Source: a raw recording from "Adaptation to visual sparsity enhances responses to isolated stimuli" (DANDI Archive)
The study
The authors image genetically targeted neurons of the motion-vision pathways in the optic lobe of living, head-fixed flies viewing light and dark patterns, and ask whether and how these neurons adapt to stimulus sparsity, that is, whether contrast changes are rare and isolated or dense. The optic lobe is built of repeating columns; neighbouring columns serve neighbouring points of the visual field.

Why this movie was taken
It is one of many recordings across cell types, not chosen for what it shows. Mi1 neurons (medulla cells of the ON, or brightening, pathway) express the calcium sensor GCaMP6f (file genotype: +; UAS-GC6f; R19F01) in a female 2-7 days old. One plane, 930 nm excitation. Top: fluorescence. Bottom: change from each pixel's clip median (grey none, white brighter, black dimmer). The clip is one minute, starting 3.3 min into a 15 min recording; 195 frames, each averaging 4 raw frames at a stated 13 frames/s (about 0.31 s per frame; the file also carries a conflicting rate of 3). Smoothed, background subtracted; motion and bleaching were not corrected for this clip. Stimulus identity and times, and scale, are not recorded. Speckle is photon noise; paired black and white edges may be tissue motion; faint stripes may be stray stimulus light.

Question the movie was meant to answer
Does calcium in Mi1 neurons change during visual stimulation, and if so where, when and in which direction?

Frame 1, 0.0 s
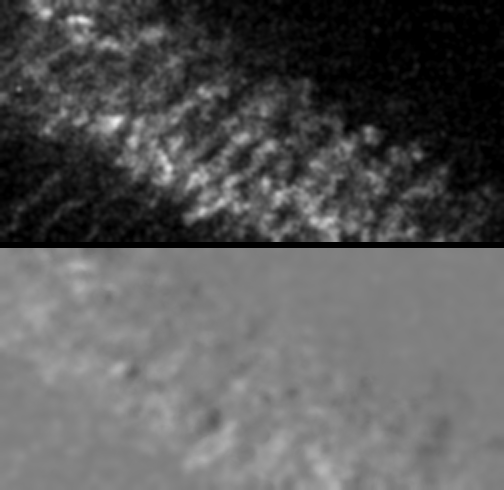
Mi1 neurons, one per column, carry brightening signals through the medulla. Known from other work: photoreceptors drive L1, which hyperpolarises when light increases and so releases less glutamate; Mi1, inhibited through glutamate-gated chloride channels, is relieved and depolarises. That synapse is not the whole switch: Mi1 keeps ON responses when it alone lacks the channel, and GABA-gated inhibition contributes [PMC6845231]. Calcium then enters, and Mi1 arbors in layer M10 excite T4 dendrites, where direction selectivity first arises in the ON pathway. GCaMP6f reports that calcium, lagging voltage by tens to hundreds of milliseconds. The experiment asks whether these responses change with how sparse the contrast changes are; adaptation would let Mi1 keep its signal in range when input becomes dense.

Here the Mi1 processes form an oblique band of neuropil, with parallel strands crossing it that are probably neighbouring columns. Arbors are brightest along one margin, probably a synaptic layer, though its identity cannot be read from this plane; brightness also reflects how much membrane and GCaMP lie there.

Calcium is near its typical level for the minute. Several column-sized patches along the bright margin and at one end of the band sit modestly above their median, while a few spots sit below. The adjoining light and dark spots could be slight tissue movement, so one frame cannot establish a visual response.

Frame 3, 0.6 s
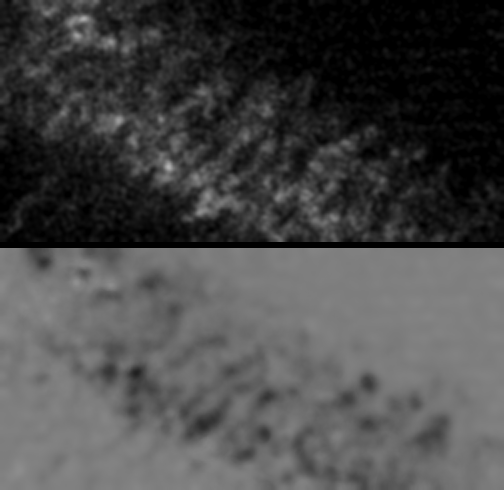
Mi1 calcium falls across most of the imaged columns. By 0.3 s column-sized patches along the bright margin and at both ends of the band have dropped below their median, and by 0.6 s the fall has deepened and spread along the strands. It is uneven: at 0.6 s the end that carries round swellings is about 55% below median, the opposite end, beside a ring-shaped arbor, only about 20%. One margin patch stays partly above median at 0.3 s, then falls too.

Mi1 signals with graded voltage, so its calcium can move down as well as up. A darkening would depolarise L1, increase its glutamate release and inhibit Mi1; driving L1 directly does lower Mi1 calcium in other work [PMC6079023]. Calcium channels would close while pumps and exchangers clear calcium. The fall could equally be recovery from a brightening before the clip. GCaMP6f unbinding makes the decline look slower than the calcium itself.

Sideways tissue movement should brighten as many places as it dims, and few brighten here, although a light-dark pair on the margin suggests some. A depth shift could dim many arbors together, but would less readily make one end lead. A neural cause is probable, not proven.

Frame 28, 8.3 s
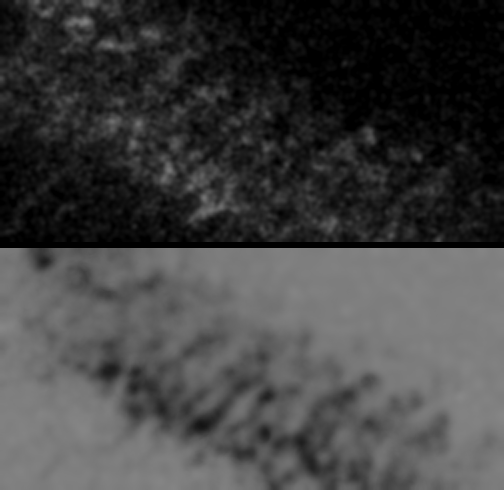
Mi1 calcium drops steeply to a low across the whole band by 1.5-1.8 s, then recovers only partway, as small rises that pass from column to column. At 3.1 s the columns at the far end of the band, away from the ringed arbor, are partly recovered, with a few patches above median, while those along the middle of the bright margin stay strongly low. The rises recur there every 0.6-1.2 s and move inward: far end at 4.9 s, next columns at 5.2 s, ringed half at 5.5 s, and again from 7.4 to 8.0 s. Crossing half the band takes about 0.4 s. By 8.3 s most columns are again well below median, though less deeply than at 1.8 s.

This ordered timing, with strands and arbors holding their places, weakens the depth-shift explanation and favours neural signals. Because columns map visual space, bright features probably crossed the scene in one direction, reducing L1's glutamate release onto each Mi1 in turn. The low that underlies the passes would fit a mostly dark scene. Without stimulus times, neither this link nor adaptation can be tested.

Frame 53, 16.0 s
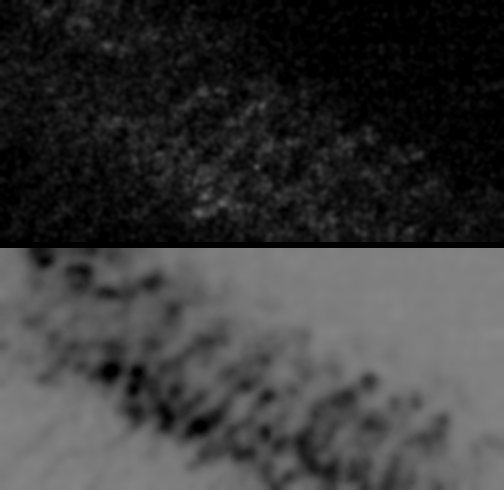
Mi1 calcium stays low across most columns, broken by local, brief rises, and then reaches a deep shared minimum. The rises still run from the far end toward the ringed arbor: at 8.6 s the outermost far-end columns reach their median, and a pass from 12.0 s at the far end lifts the middle and its strands at 12.3 s and fades near the ringed arbor by 12.6 s. At 12.9-13.5 s a patch of processes at the far end stands above its median while the middle is low, and by 14.8 s it is gone. Calcium then falls in every column group to about 80-85% below median at 15.4 s. By 16.0 s mid-band arbors have regained a little, while the columns near the ringed arbor remain at their lowest.

Such ordered rises fit columns being released from inhibition as light increases locally, with calcium then cleared within a few hundred milliseconds. The minimum probably marks a pause in bright features, so that no column is relieved. A uniform depth shift would not produce the separate rises, though it could add to the shared low. Bleaching would instead leave early frames above median. The margin darkens most probably because it holds most GCaMP, so this need not mean stronger inhibition there.

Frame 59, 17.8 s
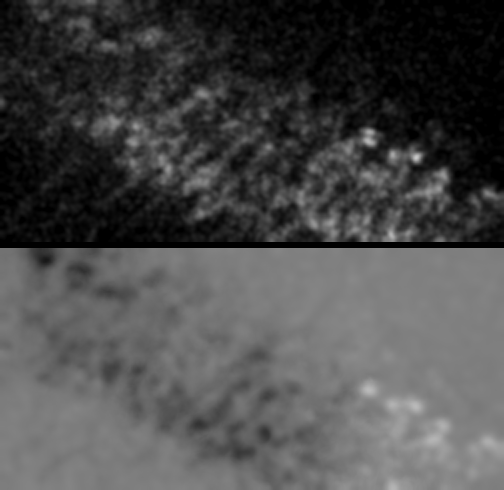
Mi1 columns now activate strongly in sequence along the band, in the same order as the earlier small rises. Calcium is still low nearly everywhere at 16.3 s. By 16.6 s it jumps above median at the end where round swellings line the margin opposite the bright one. The middle columns partly recover at 16.9 s as that end falls back, and the opposite end peaks at 17.2 s, though still below median. By 17.5 s the opposite end dims again, while the first end begins a second rise, clear at 17.8 s with weaker recovery elsewhere.

Neighbouring columns view neighbouring points, so a bright edge or stripe probably swept the scene, relieving each Mi1 of inhibition in turn. The larger swings probably mean brighter, longer or wider features than before. T4 dendrites compare such ordered delays. Arbors hold their places and the signal follows them, arguing against tissue movement or stray light. Falls within one 0.3 s frame show how quickly calcium is cleared and GCaMP6f unbinds.

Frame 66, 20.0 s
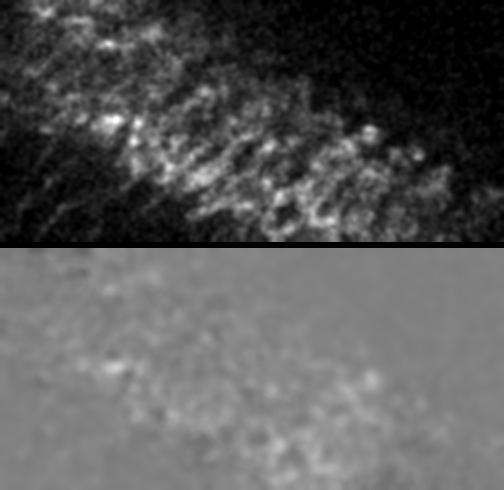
Mi1 columns repeat the ordered activation. The wave that began at the swelling-lined end reaches the middle by 18.2 s and the opposite end by 18.5 s, as columns behind it fall below median. The swelling end rises again at 18.8 s and the middle at 19.1 s, though that pass is weak near the ringed arbor. A further rise starts at the swelling end at 19.4 s while the middle drops. At 19.7 s it occupies the swelling half and reaches the middle, with the columns near the ringed arbor at a trough; by 20.0 s it spans the middle and the ringed end, while the outermost swelling end fades.

Repeated passes in the same direction, 0.6-1 s apart, strengthen the moving-pattern reading and make a single sweep unlikely. Two or three samples per cycle could alias one rhythm, but the lag between column groups is about the same for slow and fast fluctuations so far, as expected for real travel. Bright bars would release each Mi1 in turn; the dark phases restore L1's inhibition. In other work Mi1 also has an inhibitory surround, which may deepen the troughs beside active columns. No steady loss of response is evident, but these few coarsely sampled cycles cannot test adaptation.

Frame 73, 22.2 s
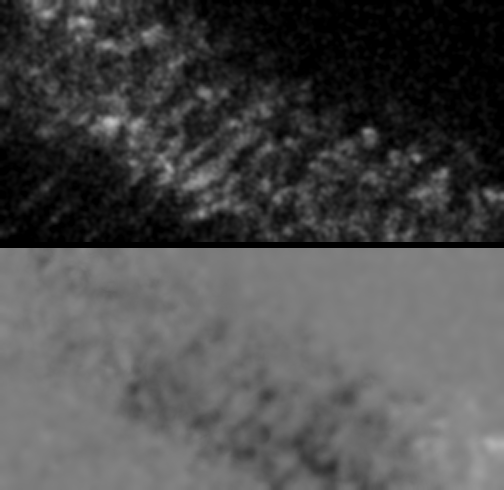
Mi1 columns keep activating in turn, but the troughs deepen. At 20.3 s calcium is above median at both extremes of the band, and by 20.6 s margin arbors between the ringed arbor and the middle have fallen. The swelling-lined end is active at 20.9 s while the middle dips. By 21.5 s the ringed end is active and the swelling end low, the same order as before. Most columns then fall by 21.8 s, and at 22.2 s the middle is well below median while the outermost columns beyond the swellings rise.

Simultaneous activity at both extremes suggests more than one bright feature in view. The uneven spacing of the rises fits irregularly placed features better than an even grating.

The final drop probably reflects renewed L1 inhibition over a wide dark region, perhaps with surround inhibition. The outer rise argues against a uniform depth shift or bleaching. Adaptation could also lower calcium, but without stimulus times it cannot be separated from darker input.

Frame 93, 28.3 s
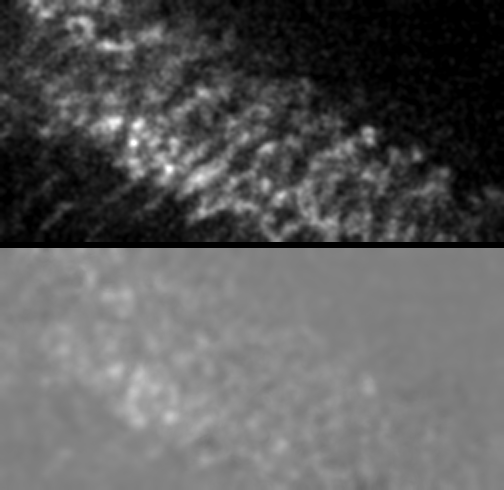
Mi1 columns still respond strongly after the deep trough, so low calcium did not mean lost responsiveness. Three passes run from the swelling-lined end toward the ringed end: one is weak, at 22.5-22.8 s; the next is strong at the swelling end and inner columns at 23.4 s, in the middle at 23.7 s and near the ringed arbor at 24.0 s; the last goes from the inner swelling columns at 24.3 s to the middle and ringed end at 24.6 s. The rises follow strands as well as arbors, as expected if depolarisation spreads through each Mi1 neuron and opens calcium channels in several layers. Calcium then falls, swelling end first, until nearly the whole band is low by 25.2-25.5 s.

It stays low to about 27.1 s apart from faint passes, and nears median in the middle at 27.4 s. A much stronger wave follows: the outermost swelling-end columns at 27.7 s, the swelling end and inner columns at 28.0 s, then the ringed-end margin at 28.3 s.

Probably bright features crossed the scene, a darker stretch let inhibition return, and a brighter or wider feature followed. The strong rebound weakens bleaching or sustained adaptation as the trough's cause.

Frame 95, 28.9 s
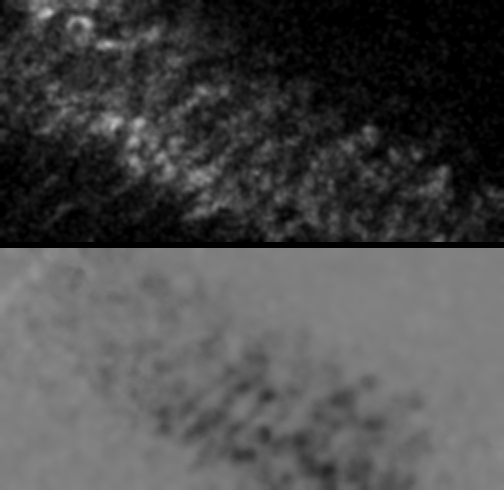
Mi1 calcium now falls as a wave along the band, in the same direction as the earlier activations. At 28.6 s the columns at the swelling-lined end have dropped below median while the margin near the ringed arbor is still above it. By 28.9 s the fall has reached the middle, and the ringed end has slipped to median or slightly below. Meanwhile the outermost columns beyond the swellings have partly recovered.

The moving-pattern reading gains support, since a dark edge crossing the scene would depolarise each L1 in turn, and its glutamate would shut down Mi1 column by column. The outer recovery may be the next bright feature arriving. Ordered offsets also matter downstream, because they end Mi1's excitation of T4 in sequence.

In the middle, the loss follows the parallel strands and sparest between them, placing it within Mi1 processes rather than in diffuse background. A tilting brain could dim one end first, but would not readily restore the outermost columns while the middle falls.

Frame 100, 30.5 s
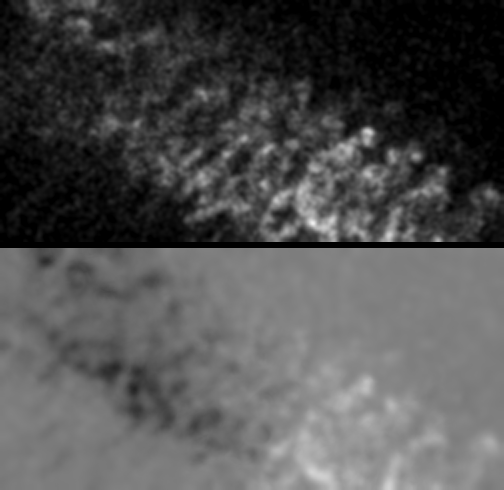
Mi1 columns go through two more activations in the same direction, a weak pass and then a much stronger one. The swelling-lined end recovers to about median by 29.2 s, with one swelling clearly above it, and the middle partly recovers at 29.5 s as that end slips back. This supports the outer recovery at 28.9 s being the next bright feature arriving. At 30.2 s the middle is deeply low again while the outermost columns rise, and by 30.5 s calcium surges through the swelling end, in swellings, strands and deeper arbors alike, while the ringed-end margin is strongly low.

The surge takes about one frame, consistent with fast calcium entry once L1's inhibition lifts. The same columns responding so differently about 1.3 s apart probably reflects brighter or longer light, or less preceding darkness, though coarse sampling could clip the weaker peak. A stronger later response shows no progressive loss here, but cannot test adaptation without knowing the stimulus.

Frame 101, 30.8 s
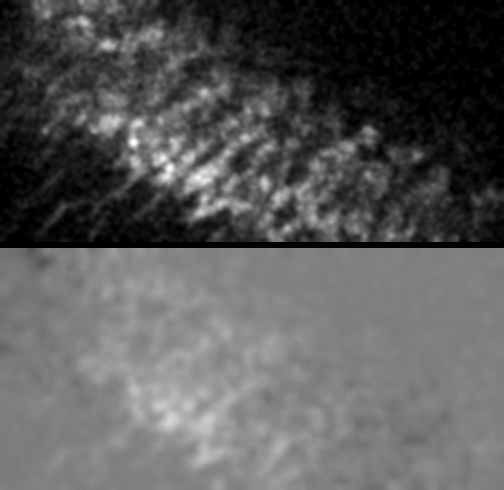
The strong activation has moved on to the next Mi1 columns. In one frame, calcium in the middle and along the ringed-end margin swings from strongly low to above median, while the swelling-lined end falls from its surge to about median or slightly below. The outermost spot at the ringed end is still low, as expected if the wave has not fully arrived.

A large response in successive columns suggests a stronger bright feature crossing the scene, rather than a local change in excitability at the swelling end. Each Mi1 is probably released from L1's glutamatergic inhibition as the light reaches it, then inhibited again as the light passes.

Thin fibres beyond the bright margin also become visible, with a faint rise along them. They are probably Mi1 axons or cell-body fibres carrying the depolarisation past the dense arbors, though a small depth shift could help reveal them. Such a shift alone would not reverse the two ends in opposite directions.

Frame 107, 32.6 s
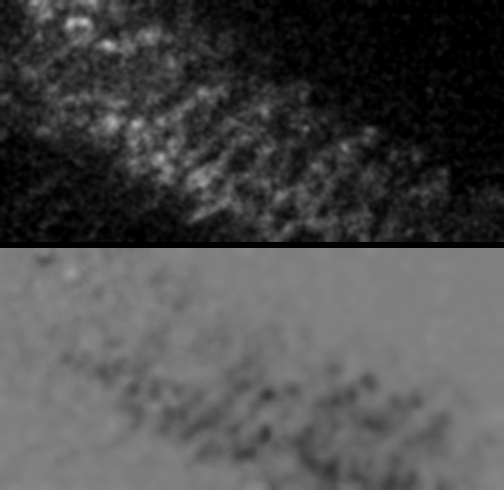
Mi1 columns pass the strong activation on to the ringed end, follow it with two more passes in quick succession, then shut down. At 31.1 s calcium is above median at the outermost ringed end, completing the earlier wave, while the swelling-lined end is already active again and the middle dips. That second pass fills the middle at 31.4 s and the ringed-end margin at 31.7 s, as the outermost swelling-end columns start a third.

The swelling end thus activates about every 0.6 s, the short end of the earlier range. Two samples per cycle alone could not fix a direction, but each pass moves on by about the same distance per frame as the slower ones did. By 32.0 s most columns sit mildly above median, probably because closely spaced brightenings leave calcium clearance and GCaMP6f unbinding incomplete.

The fall starts at the swelling end at 32.3 s and covers most columns by 32.6 s, with the ringed arbor still slightly high, probably as darkening restores L1's inhibition in the same order. The thin fibres fade with the ringed-end columns, fitting falling calcium there, though a depth shift could contribute.

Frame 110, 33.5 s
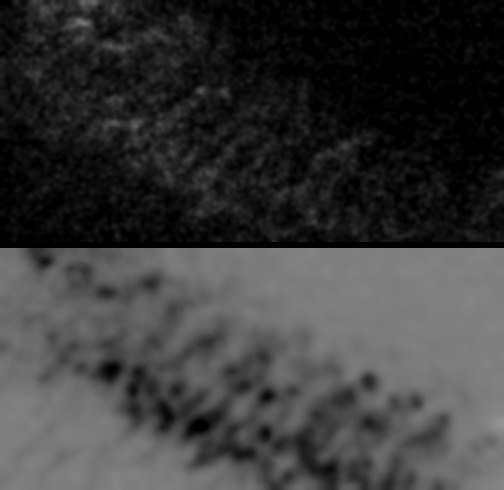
Mi1 columns shut down together, and no wave of activation crosses the band to interrupt the fall. The swelling-lined end, already low at 32.6 s, nears its floor by 32.9-33.2 s and stays there. The middle and ringed-end margin keep losing calcium until 33.5 s, and the ringed arbor itself goes from slightly high to clearly low, so the ringed end again falls last. Counted from 32.0 s, the swelling end loses half its signal about 0.5 s before the ringed end does.

Probably a broad dark region, or the end of a run of bright features, left L1 releasing glutamate across all these columns. Mi1's calcium channels would then stay closed while pumps and exchangers lower calcium toward a floor. The fall is slower than the one-frame drops between passes, perhaps because closely spaced activations had loaded the cells with calcium and GCaMP6f unbinds slowly.

Such a shared loss is harder to separate from a depth shift than a travelling wave is, but the arbors still visible hold their places sideways. The order from one end to the other favours inhibition.

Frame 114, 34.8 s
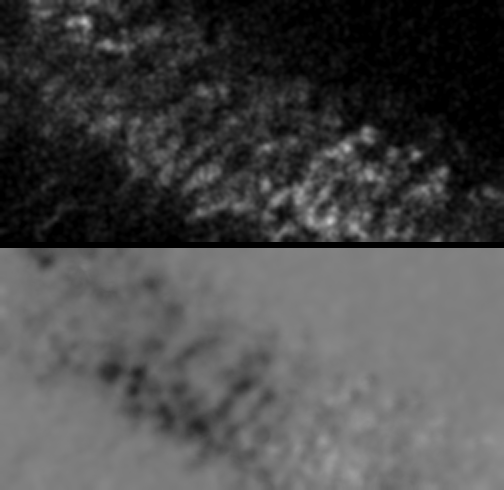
Mi1 columns reach a shared low nearly as deep as that at 15.4 s, then reactivate. By 34.2 s calcium is so low across the band that the arbors nearly vanish, with no column spared, so L1 was probably inhibiting all of them. By 34.5 s margin arbors in the middle and the nearer columns of the swelling-lined end partly recover while the outermost columns stay dark. By 34.8 s calcium at the swelling end reaches about its median, outermost columns included, with arbors there above it; the ringed end recovers only partway and the middle remains below median.

This onset does not follow the earlier order from the swelling end inward; the rise moved outward, from the middle to the outermost columns. Probably a new pattern appeared, or a broad brightening reached columns unevenly, though coarse sampling could hide a pass. The large rebound shows that Mi1 kept its capacity to respond after about two seconds of low calcium. Arbors returning to focus could add to the shared rise, but the outermost columns' delay favours calcium entry.

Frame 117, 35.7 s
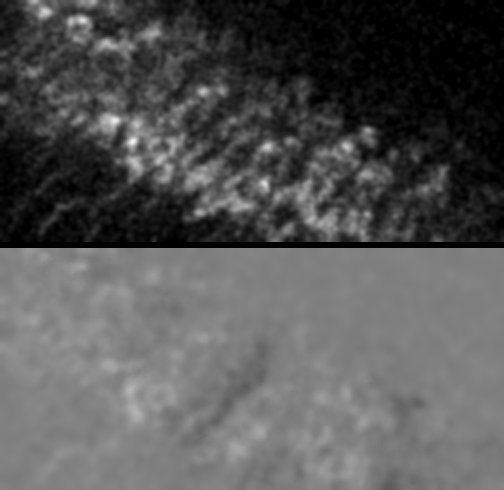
Mi1 columns at the ringed end now activate, in a step of their own rather than as the tail of a wave from the swelling end. The outermost swelling-end columns slip back at 35.1 s, and the columns between them and the middle edge up to their median by 35.4 s while the ringed-end margin is still low. By 35.7 s calcium at the ringed end swings above median in one frame, through arbors and strands, as the outermost swelling-end columns fall further.

Between the two active groups, a narrow strip running along the strands stays low throughout. A wave coming from the swelling end should have crossed these columns before reaching the ringed end, so the old order is not restored; a separate bright feature probably entered the part of the scene viewed by the ringed end. The strip's one or two columns probably have no bright feature in view yet and remain inhibited by L1, with surround inhibition possibly adding to it; a slight sideways tissue shift could sharpen its edge.

The thin fibres beyond the bright margin brighten with the ringed-end columns, supporting calcium entry along Mi1 processes, though refocusing could contribute.

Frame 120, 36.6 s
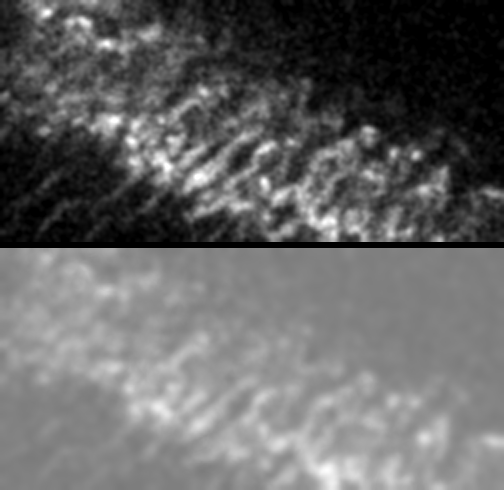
Mi1 columns complete an activation that runs the opposite way to the earlier waves. Calcium, already above median at the ringed end, rises in the middle at 36.0 s, filling the narrow low strip, while the outermost swelling-end columns are still below median; these rise at 36.3 s and strengthen at 36.6 s. The strip was therefore a late stage of this pass, its columns not yet released from inhibition. The whole band is now high together, the counterpart of the shared low at 34.2 s, with no trough crossing it.

Probably the pattern now moves from the points viewed by the ringed end toward those viewed by the swelling end, and the scene is brighter or its bright features closer together, so calcium does not clear between them. One pass is weak evidence for a new direction. In other work Mi1 answers a lasting light step with a transient that settles to a plateau [PMC13211874], but 0.6 s is too short to test that or adaptation here.

The arbors keep the pattern and position they had during the earlier waves, and gaps between strands stay nearer median. Most of the increase is therefore calcium in Mi1 processes, with little help from refocusing.

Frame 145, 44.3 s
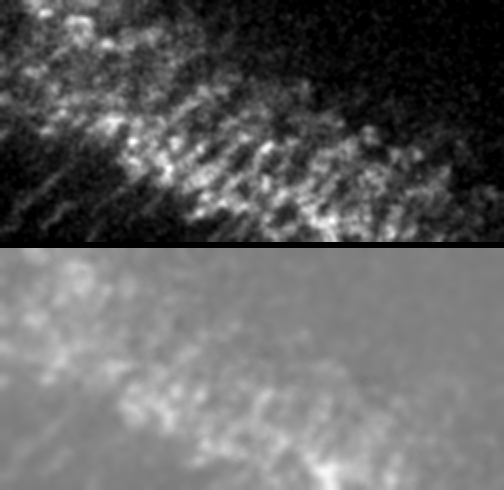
Mi1 columns settle into a raised calcium state, about 50% above the clip median, while activity keeps travelling, now from the ringed end toward the swelling-lined end. Both troughs and rises go this way. The ringed end falls first, from 37.5 s, while the swelling end is still high at 37.8 s; by 38.5 s the swelling end has dropped to about median as the ringed end recovers. A rise is then strong at the ringed-end margin and thin fibres at 39.1 s and fills the swelling end by 39.7 s. Another goes from the ringed end at 41.8 s through the inner columns at 42.2 s to the outermost at 42.5 s. Half the band is crossed in about 0.35 s, close to the earlier speed but reversed. By 43.1-44.3 s elevation is broad but moderate.

Probably the pattern's motion reversed and the scene became brighter, or bright features came too often for calcium to clear. The lag is similar for slow and fast fluctuations, so aliasing is an unlikely cause of the reversal.

Swings are smaller relative to the mean, about 10% against nearly 20% before. In other work Mi1 adapts almost at once to contrast [PMC8967382]; lower contrast, overlapping responses or indicator saturation would do the same. Arbors keep their pattern, so a lasting depth drift is unlikely, and bleaching would lower the level.

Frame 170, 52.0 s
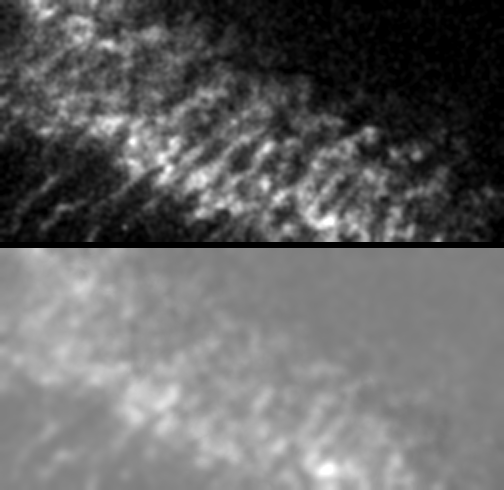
Mi1 columns keep their raised calcium for nearly eight more seconds, with smaller differences between groups, and rises continue to travel from the ringed end toward the swelling-lined end. By 48.0-49.5 s the middle and its margin toward the ringed end have eased, though still above median, while arbors along the bright margin at the inner swelling end stay high and the outermost columns sit near median. A clear pass follows: the ringed end at 50.5 s, the middle at 50.8 s, then a surge in the swellings and outermost columns at 51.1 s, to nearly three times their median at the extreme. By 52.0 s the swelling end has moderated apart from one persistently bright arbor.

Probably bright features keep crossing the scene, each relieving Mi1 columns in turn, while frequent brightening or a brighter mean keeps calcium from clearing fully.

The plane shifts briefly: from about 47.7 to 50.2 s strands sharpen, small below-median spots appear, a ring-like arbor profile emerges by 49.5 s, and the thin fibres dim without a matching fall in ringed-end calcium. The arbor pattern then returns close to its earlier form. Local changes in that window are therefore uncertain, but the raised level, present before and after it, is not explained by this shift. Nor can bleaching explain it. Adaptation remains untestable.

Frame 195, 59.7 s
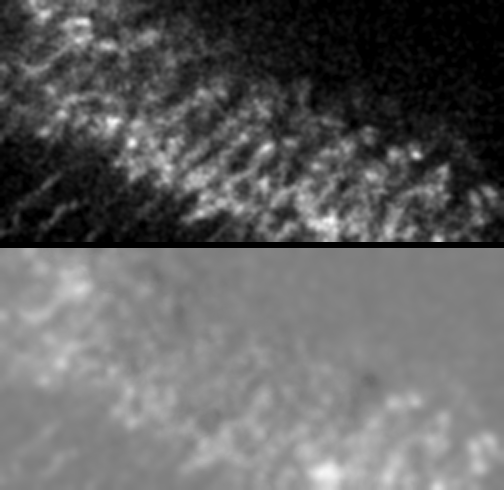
Mi1 columns keep a raised calcium level, about 55% above the clip median, while activity still travels along the band from the ringed end to the swelling-lined end. At 53.2 s calcium is high nearly everywhere, most at the margin between the ringed arbor and the middle. A trough passes at 55.7 s through the middle, then reaches the swelling end at 56.0 s, when the margin is strong again. By 57.2 s the swelling end and outermost columns strengthen as the margin moderates. The outermost columns swing most, repeatedly to two to three times their median. At 59.7 s the middle is near median with both ends above it, much as at 55.7 s, so this is probably another passing trough; the level shows no clear decline before it.

Local brightening and darkening probably still lift and restore L1's inhibition in successive columns, with motion opposite to that of the first half minute.

The ringed arbor changes outline slightly at 58.5 s and a process beside it is clearer by 59.7 s, but the arbors as a whole keep their pattern, so movement contributes little to the raised level.

Over the minute, Mi1 calcium both rises and falls, column group by column group, as moving light and dark features would produce. Responsiveness persists, but without stimulus times adaptation is untested.

